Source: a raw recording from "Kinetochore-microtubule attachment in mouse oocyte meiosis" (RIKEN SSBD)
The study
The authors ask how the stability of kinetochore-microtubule attachments is regulated in space and time during meiosis I in mouse oocytes, including its relation to bivalent stretching, Aurora B/C kinase and phosphatase activity.

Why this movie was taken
It is one of several similar recordings of oocytes expressing an outer and an inner kinetochore marker; the folder says the first 5 h of meiosis I. It was not chosen for what it shows and may be uneventful. Left: confocal fluorescence, maximum projection of 17 planes 1.5 µm apart; green is Hec1-mEGFP (outer kinetochore), magenta is tdTomato-CENP-C (inner kinetochore). Right: transmitted light, middle plane only. 14 frames about 19.5 min apart, 0 to 253.2 min; 0.060 µm per pixel, field 27 µm. One frame is missing and black. The stage at the first frame is not recorded, and no treatment is stated; the meaning of "Nuf" in the file name is unsure. Projection hides depth; whole-field jumps are probably re-centring. Images are smoothed, gamma 0.8, fixed contrast per channel for this movie alone, bleaching uncorrected; a weak channel can show mostly background.

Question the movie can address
How do the distribution, brightness and relative positions of the outer and inner kinetochore markers behave over the recorded hours?

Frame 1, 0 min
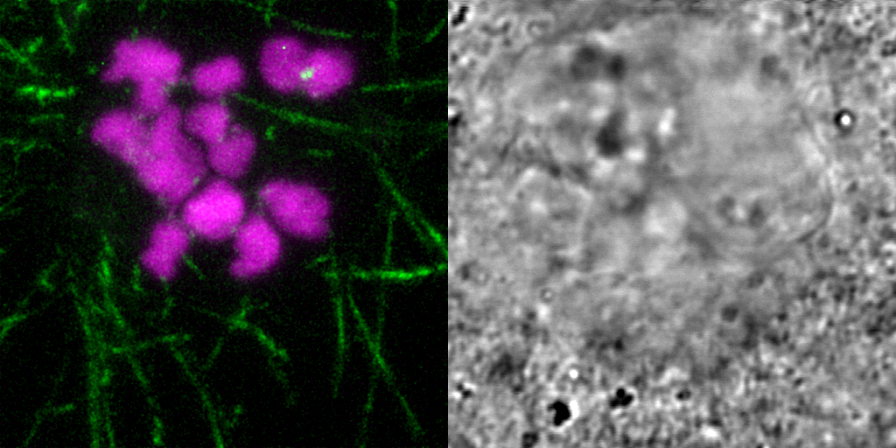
In meiosis I, a mouse oocyte must separate 20 bivalents, each a pair of homologous chromosomes joined by crossovers. Once the nuclear envelope breaks down, the acentrosomal oocyte builds a spindle around them over several hours. CENP-C anchors each kinetochore to centromeric chromatin, while Hec1, within the Ndc80 complex, binds microtubules. Attachments are known to start out unstable and firm up later as Aurora B/C and phosphatase activities shift, and bivalents stretch when homologous kinetochores are pulled apart. The two markers should report this as paired foci whose spacing changes.

This oocyte appears to be close to nuclear envelope breakdown, before a spindle exists. Its bivalents are condensed, scattered and some overlap in projection, and they lie in a granule-poor area still partly bounded by a smooth, curved edge in transmitted light, probably the nucleus or its remnant. Long fibres in the Hec1 channel fill the surrounding cytoplasm and largely spare the chromosomes, so excess Hec1 is probably decorating cytoplasmic microtubules. Sister oocytes already carry such fibres around an intact nucleus, so they are not an early spindle.

CENP-C signal covers whole chromosome bodies a few micrometres wide rather than centromeric points. In sister oocytes it forms discrete points inside the intact nucleus and floods the chromosomes only as the nucleus is lost, so this is probably an excess pool that has spread over chromatin, and it supports a stage at or just around breakdown. Hec1 is only faint at the chromosome edges, apart from one bright pair of dots that could be kinetochores or aggregates. Attachment cannot be judged yet.

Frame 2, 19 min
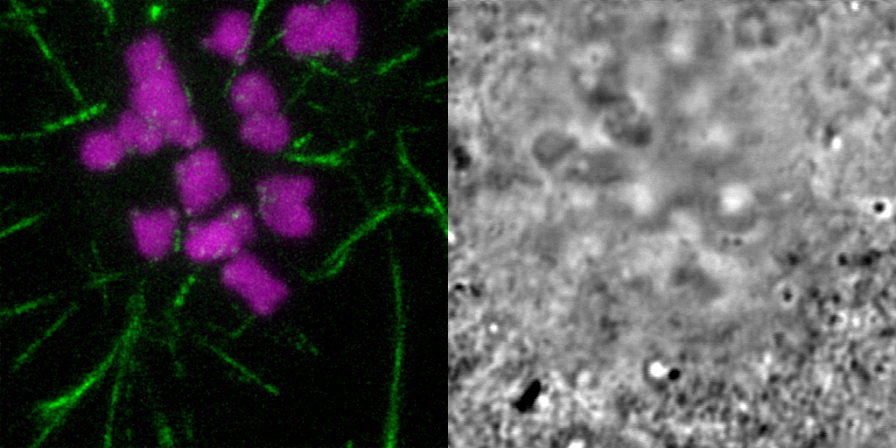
The oocyte has probably now completed nuclear envelope breakdown: the smooth curved boundary seen in transmitted light is no longer evident, although that view covers only one plane. With the barrier gone, cytoplasmic tubulin and microtubule nucleators can reach the chromosomes, and in mouse oocytes generally, microtubules then build up around them. Here that has barely begun. Short Hec1-decorated segments lie between or alongside a few bivalents, but in projection they could pass above or below, and most long fibres remain peripheral.

Small, weak Hec1 foci stand out somewhat better on several chromosomes, often at corners or edges, as expected if Ndc80 complexes are loading onto kinetochores. The bright pair of dots seen earlier is not recognisable, so it may have been an aggregate or have left the imaged volume. The bivalents have rearranged and several are better separated, yet they show no common axis and no consistent stretching, so there is still no sign of sustained opposing pull on homologous kinetochores.

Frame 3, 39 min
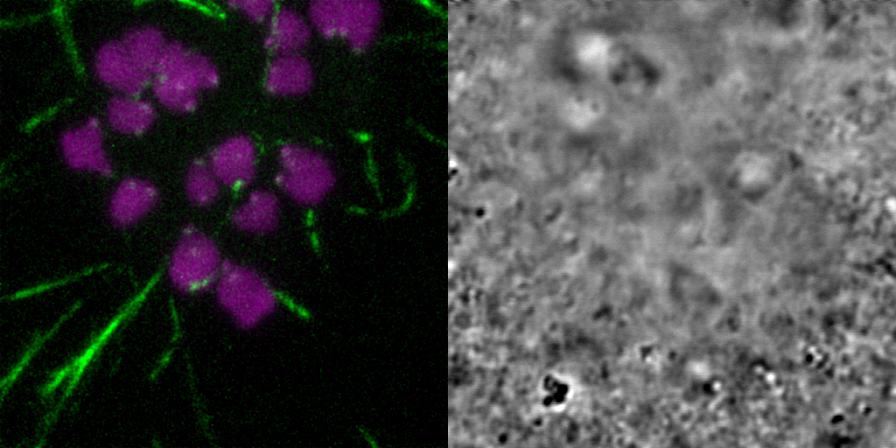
The bivalents are individualising and their kinetochores are becoming easier to recognise, consistent with continued Ndc80 loading early in prometaphase. Discrete Hec1 foci now sit at the corners of many bivalents, and several coincide with small local peaks of the CENP-C-listed signal. This supports that marker being CENP-C, with a large excess pool over the chromatin. The chromatin signal is dimmer overall, through pool loss or bleaching.

On several bivalents both visible foci lie on the same side, often facing the space between chromosomes, rather than at opposite ends. That fits homologous kinetochores not yet pulled apart, and in other mouse oocytes chromosomes first gather around a microtubule mass. Here the interior holds only diffuse Hec1 signal and a few short segments, so such a mass is a guess.

One bright Hec1 segment meets a bivalent edge near the centre, perhaps an early contact, but projection cannot establish attachment. Pointed corners alone do not show sustained stretching.

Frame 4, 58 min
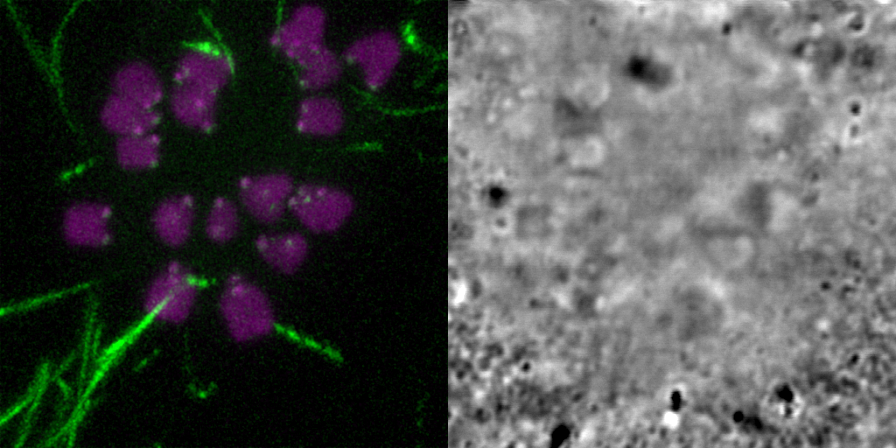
The bivalents are now organising around a shared interior, with many kinetochores turned toward it. They form a loose ring: bivalents on one flank carry their Hec1 foci on the edge facing the centre, those opposite do the same from their own side, and the lower ones point inward too. This coordinated orientation strengthens the earlier guess of a central microtubule mass. In other mouse oocytes, chromosomes ride on the surface of such a mass, with kinetochores probably making weak, lateral contacts. The interior still holds only a diffuse Hec1 haze, so the mass itself is inferred.

CENP-C peaks stand out better as the chromatin-wide signal fades, and many adjoin Hec1 foci, as expected for inner and outer layers of one kinetochore.

Where two foci are visible on a bivalent, they often share the inward side, arguing against opposing pull or stretching. The bright segment touching a central bivalent at 39 min is no longer recognisable there, so it gives no evidence of a lasting attachment.

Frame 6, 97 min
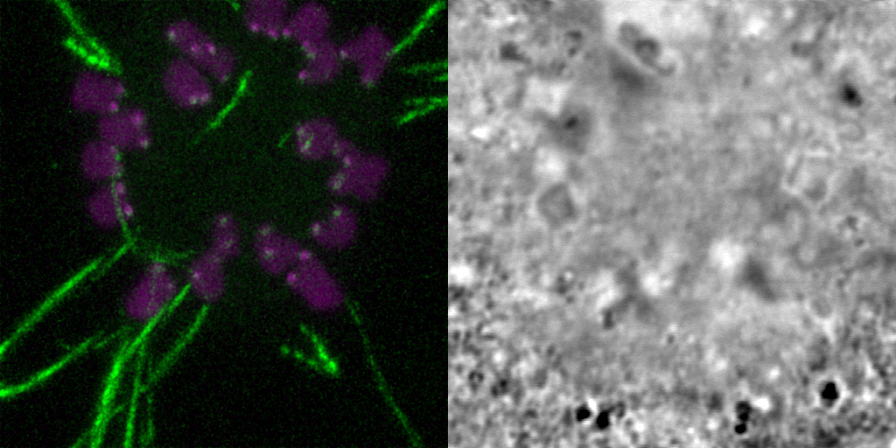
The bivalents have moved out of the shared interior and now form a ring about 15 µm across, around a cleared space roughly 7–12 µm wide, with most kinetochores lining its inner face. At 58 min several bivalents still crossed the middle; by 78 min that area was largely clear, and at 97 min the ring is better defined. In other mouse oocytes, chromosomes move over the surface of an apolar microtubule mass toward the rim of the future equator, forming a prometaphase belt (PMC12457643), and an end-on view of one would look like this. Rotation of the assembly could also contribute. The interior's diffuse Hec1 haze, clearly above that outside the ring, fits such a mass but does not resolve it.

Hec1-decorated fibres now skirt the inner edge on one flank beside kinetochore foci and meet thicker cytoplasmic bundles at a corner, which may reflect lateral contacts or just overlap.

Paired foci mostly still share the inward side, so opposing pull is not evident. One elongated, two-lobed body at the lower edge could be a stretching bivalent or two overlapping ones.

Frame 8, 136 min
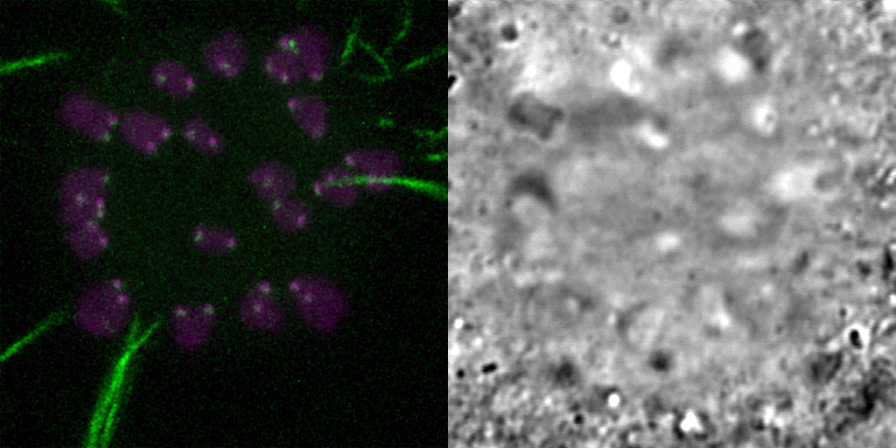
A few small bivalents inside the ring are now bi-orienting, and they already point roughly the same way. At 117 min about three such bodies carried a kinetochore at each end, the pairs about 1.3–1.6 µm apart; at 136 min about four do, 1.4–1.9 µm apart, and their axes lie within about 20° of one another. This suggests that the microtubule mass is acquiring a common axis, although so few pairs could share a direction partly by chance or viewing angle.

Most other bivalents are more evenly spaced around the shared interior, with kinetochores still facing inward. Several project inside the ring, and in transmitted light many coincide with bright, probably defocused spots, while flank bivalents show sharper outlines, so the chromosomes appear to occupy different depths. A tilted belt or a shell over a rounded microtubule mass now fits better than the flat, end-on belt suggested at 97 min.

The Hec1 fibres along the inner flank and in the interior were gone by 117 min, weakening the suggestion of lasting lateral contacts there. A new bundle crosses bivalents on the opposite flank, but could merely overlap them.

Paired foci on lower-edge bivalents still share the inward side. Stretching is not general, so strong opposing pull remains undemonstrated.

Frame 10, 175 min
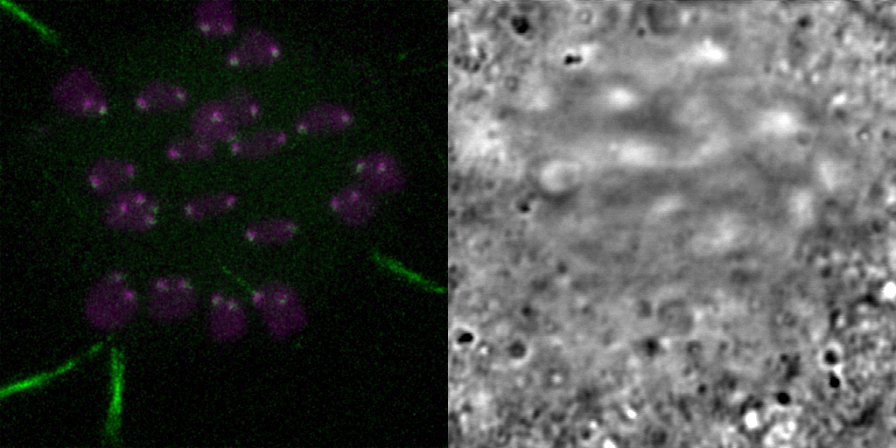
The assembly's common axis is now firmly established, and bivalents are bi-orienting along it. At 136 min about four small bivalents were loosely parallel; at 156 min four interior ones were almost exactly so, and now about seven are, within a few degrees of each other and elongated. Their Hec1/CENP-C foci lie roughly 2.2–3.0 µm apart in projection, against 1.4–1.9 µm at 136 min, so homologous kinetochores are probably being pulled toward opposing poles as the microtubule mass becomes bipolar. Changing tilt could expose some of this spacing, but not easily such shared orientation. The axis itself has turned by about 30° in the image plane since 136 min, steadily and with the bivalents keeping parallel, so the young spindle probably rotates as a unit.

The interior bivalents lead, while those at the edges lag, matching reports that chromosomes reaching the inner region of the equator stretch earlier than those outside (PMC12457643). Lower-edge bivalents still hold both foci on the inward side, yet several pairs are spread along the same axis, as if their kinetochores engage the spindle surface while the arms hang outside. Alignment is incomplete: bivalents remain widely spread along the axis, with no metaphase plate.

This axis lies close to the image plane, so the end-on belt proposed at 97 min could hold only if the assembly has since turned. The bundle crossing flank bivalents at 136 min has gone, favouring overlap or transient contact.

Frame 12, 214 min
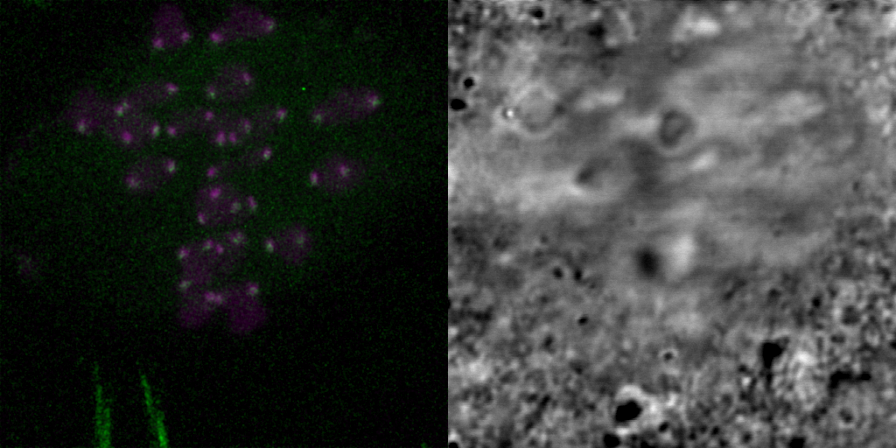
The spindle is now gathering many bivalents toward its middle and stretching some of them further, so bi-orientation and congression are advancing together. By 195 min most kinetochore pairs already shared one slightly tilted axis and the lower-edge bivalents had begun to bunch, but bivalents were still spread as widely along the axis as at 175 min. At 214 min many form a loose band across that axis, resembling an incipient metaphase plate, and their spread along it has fallen by about a quarter. About ten pairs now lie along the axis; the widest are roughly 3.2–3.5 µm apart in projection, against at most about 3 µm at 175 min. The typical pair stays near 2.4 µm, so the extra stretch is confined to some bivalents. Their chromatin is drawn out between the foci, supporting real stretching, though rotation may contribute.

The Hec1 haze and granule-poor zone are elongated along the same direction, as expected of a bipolar spindle, whose microtubules remain unresolved.

Alignment is incomplete: a few bivalents sit well off the band toward either pole, some of them well stretched, so bi-orientation seems not to require arriving at the plate. The lowest bivalents still hold their kinetochores inward with arms hanging outside. Attachment stability itself is not measured here.

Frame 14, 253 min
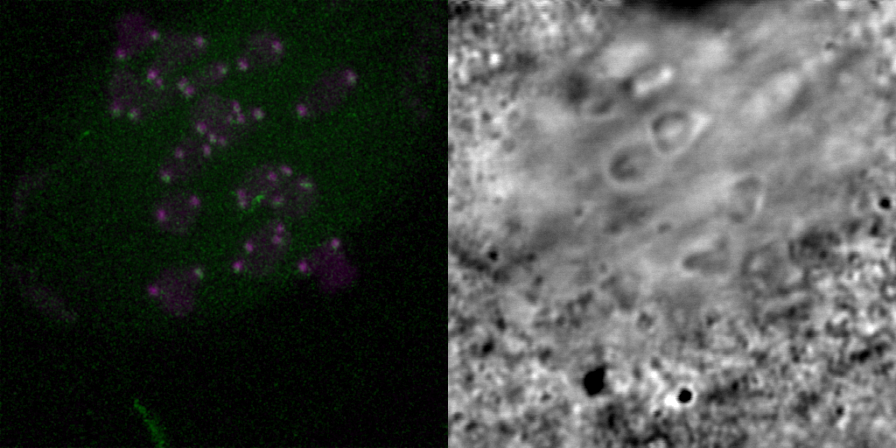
The spindle is holding the bivalents bi-oriented and is still gathering them toward its middle, but has not formed a tight metaphase plate. Most kinetochore pairs still share one axis, now tilted about 10° more steeply, and the Hec1 haze and granule-poor zone follow it, with faint parallel streaks in transmitted light. The whole spindle has therefore probably continued to turn.

The widest pairs remain about 3.5 µm apart and many others about 2.2–2.4 µm, so stretching has levelled off in projection, perhaps as spindle pull is balanced by chiasmata. The band crosses the new axis and its central part is somewhat narrower than at 214 min, yet outlying bivalents still extend it to about 13–14 µm along the axis. Congression is thus continuing slowly and is incomplete.

The bunched lower bivalents have spread out. Bivalents at both flanks keep their kinetochores inward, separated along the axis, with arms outside, as expected at a spindle surface. A short Hec1 streak among the lower bivalents may be a fibre or aggregate.

Chromatin still links the paired foci I can follow, so anaphase is not evident. Aligned, stretched pairs suggest load-bearing attachments, but their stability is not measured.

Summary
In mouse meiosis I, an acentrosomal spindle must capture both homologous kinetochores of each bivalent, pull them toward opposite poles and balance that pull against chiasmata. At 0 min the bivalents were scattered in what was probably the nucleus or its remnant, whose boundary was no longer evident by 19 min. Hec1 foci became recognisable by 39 min. From 58 to 97 min the bivalents cleared a shared interior and formed a ring about 15 µm across with kinetochores facing inward, as if riding on a microtubule mass, which is inferred only from a Hec1 haze. Three or four small interior bivalents had kinetochores at opposite ends at 117–136 min and pointed roughly the same way; about seven were closely parallel at 175 min, so the mass was probably becoming bipolar. The shared axis turned by about 50° in the image plane from 136 to 253 min. By 214 min about ten pairs were aligned, the widest about 3.2–3.5 µm apart, and many bivalents formed a loose band, which narrowed somewhat by 253 min. Stretch had then levelled off, and no tight plate or evident anaphase appeared.

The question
The movie answers this partly. Distribution is clearest: kinetochores go from faint and unordered (0 min), to inward-facing around a ring (97 min), to pairs sharing one axis (175–253 min). Typical spacing of bi-oriented homologous kinetochores rises from about 1.7 µm (136 min) to 2.4–2.5 µm (175 min) and then holds, while the widest pairs reach about 3.5 µm; projection and rotation affect these lengths. CENP-C changes from chromatin-wide signal to distinct foci, whose brightness above their surroundings stays nearly level from 58 to 253 min. Hec1 foci brighten over the first hour or so, then dim to roughly half to two-thirds of their 97 min level by 253 min; sister oocytes show no such late fall, so depth or bleaching may explain it. A fixed displacement of about 0.15 µm between the two channels prevents reading single kinetochores directly. Comparing both ends of each pair cancels it and places Hec1 about 50 nm outside CENP-C on average, the expected order, but leftover chromatin-wide CENP-C could produce part of that. Attachment stability is not measured.

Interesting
1. Hec1-decorated cytoplasmic fibres are abundant up to about 97 min and then decline until few remain at 253 min, while Hec1 haze in the spindle region nearly doubles from 58 min. Total Hec1 signal falls by only about a fifth, and sister oocytes also lose their fibres, so bleaching or fibres leaving the field is an unlikely full explanation. Microtubules, tubulin or Hec1 may be shifting to the spindle. Confidence is moderate for the redistribution and low for the cause, because the fibres could be Hec1 assemblies. Tubulin co-imaging, lower Hec1 expression and brief nocodazole treatment would test this.

2. Chromatin-wide CENP-C falls about threefold from 58 to 253 min while centromeric foci hold their brightness, which uniform bleaching cannot produce. Sister oocytes do the same, and show that this pool covers the chromosomes only around nuclear breakdown, after CENP-C had been confined to points within the nucleus. A loosely bound excess pool is probably lost. Confidence is fairly high for selective fading and moderate for the mechanism, since recruitment to kinetochores could offset bleaching there. FRAP, expression titration and endogenous tagging could separate these.

3. Interior bivalents stretch first, some are well stretched while still off the band (214 min), and flank bivalents spread their kinetochores along the axis with arms outside (175–253 min). Bi-orientation may precede congression and begin from side-by-side kinetochores on the spindle surface; earlier stretching in the inner region has been reported (PMC12457643). Confidence is moderate. Three-dimensional kinetochore tracking with faster imaging and labelled microtubules, plus cold-stable fibre assays, would test it.

